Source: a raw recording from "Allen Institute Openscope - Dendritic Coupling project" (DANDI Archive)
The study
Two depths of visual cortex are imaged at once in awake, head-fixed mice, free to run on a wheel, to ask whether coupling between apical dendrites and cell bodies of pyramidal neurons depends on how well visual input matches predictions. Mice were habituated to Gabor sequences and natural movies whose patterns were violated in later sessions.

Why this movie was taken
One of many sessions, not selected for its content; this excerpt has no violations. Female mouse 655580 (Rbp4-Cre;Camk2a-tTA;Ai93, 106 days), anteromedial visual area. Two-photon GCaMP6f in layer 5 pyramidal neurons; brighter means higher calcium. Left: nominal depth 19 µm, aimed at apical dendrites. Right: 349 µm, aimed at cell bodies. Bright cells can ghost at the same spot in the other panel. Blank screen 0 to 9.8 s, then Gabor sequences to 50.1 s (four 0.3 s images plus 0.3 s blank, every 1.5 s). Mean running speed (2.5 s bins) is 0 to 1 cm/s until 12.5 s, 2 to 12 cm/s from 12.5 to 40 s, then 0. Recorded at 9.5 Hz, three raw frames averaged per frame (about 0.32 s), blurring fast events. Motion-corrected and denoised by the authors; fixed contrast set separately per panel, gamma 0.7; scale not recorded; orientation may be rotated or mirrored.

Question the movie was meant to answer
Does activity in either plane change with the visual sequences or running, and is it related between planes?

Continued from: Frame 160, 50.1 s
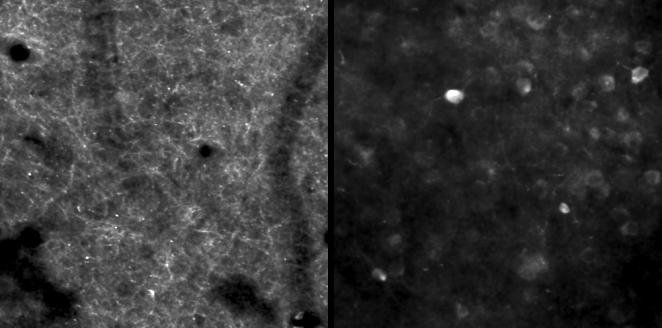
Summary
Layer 5 pyramidal neurons join deep somata to apical tufts in layer 1. In other work, back-propagating sodium spikes and dendritic calcium spikes couple the two compartments. GCaMP6f shows both active here in brief, sparse bouts. On the blank screen, deep neurites and short tuft segments flash (1.3 s), and a tuft branch and a deep process share a double rise (6.9 to 9.1 s). Around running onset, somata fire and a long tuft branch blazes (13.2 to 13.9 s); a second group of branches follows and clears together (14.5 to 15.8 s). During running, tuft events come every second or two, and several re-use the same branches (14.8, 25.5, 28.4 and 30.3 s; 20.5 and 24.3 s). Somata often fire at other times (34.0 and 39.1 s). After running stops, tuft events become sparser but continue (42.2 and 47.0 s). At 48.9 to 50.1 s a ring-shaped neuron bursts and slowly clears its calcium. The spread along branches suggests regenerative or back-propagating spikes, but this movie cannot tell them apart.

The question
Partly. The active tuft area averages about four times its blank-screen level during running (12.6 to 40 s) and about twice that level afterwards; the deep plane rises about twofold, then 1.5-fold. This is consistent with arousal, but there is one running bout, overlapping the Gabors. Events at 6.9 and 42.2 s, and comparable bouts in the same mouse two days later when it was nearly still, show running is not required. Neither plane's summed activity follows the phase of the sequence, and many sequences pass quietly; averaging could hide weak or fast responses.

Some coupling between planes is likely. One branch set returns with the same deep patch at 20.5 and 24.3 s, another with a faint deep glow at 14.8, 25.5, 28.4 and 30.3 s, and a third with an edge patch at 20.5, 21.8 and 47.0 s. These pairs were picked from many and no trunk is traced. Other cells look uncoupled: one ring-shaped soma fires six times (14.2, 20.2, 30.6, 39.4, 45.1 and 48.2 s) with no tuft branch common to all. Its tuft may lie elsewhere, or its spikes may fade on the way. In V1, almost all tuft events had a proximal partner, at least 40% of somatic events attenuated towards the tuft, and running and visual stimulation raised activity without changing coupling (PMC6974354). Without violations, prediction effects are untested.

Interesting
1. The long forked branch and V-shaped pair fire together at 14.8, 25.5, 28.4 and 30.3 s, but at 37.5 s the forked branch fires without the V. They may be one tuft with an occasional branch-specific event, rare in V1 (about 3% of transients; PMC6974354), or two cells sharing input. High confidence in the repetition, low in which explanation holds. Test their correlation across the full session against shuffled data, then trace the branches.

2. Deep patches lying among a recurring branch set tend to fade slightly later than the branches (20.8 s), as out-of-focus parent somata would. Moderate confidence in the pairing, low in its being a soma. A volume stack following the trunk between the planes would decide.

3. A few somata stay bright throughout, one filled across its nucleus (0.0 to 50.1 s); its unsaturated rim changes by little more than 10%. This may reflect high indicator expression or poor calcium control rather than firing. Persistence is clear; the cause is a guess. Test with unsaturated raw traces, targeted electrical recordings, and histology for nuclear GCaMP.

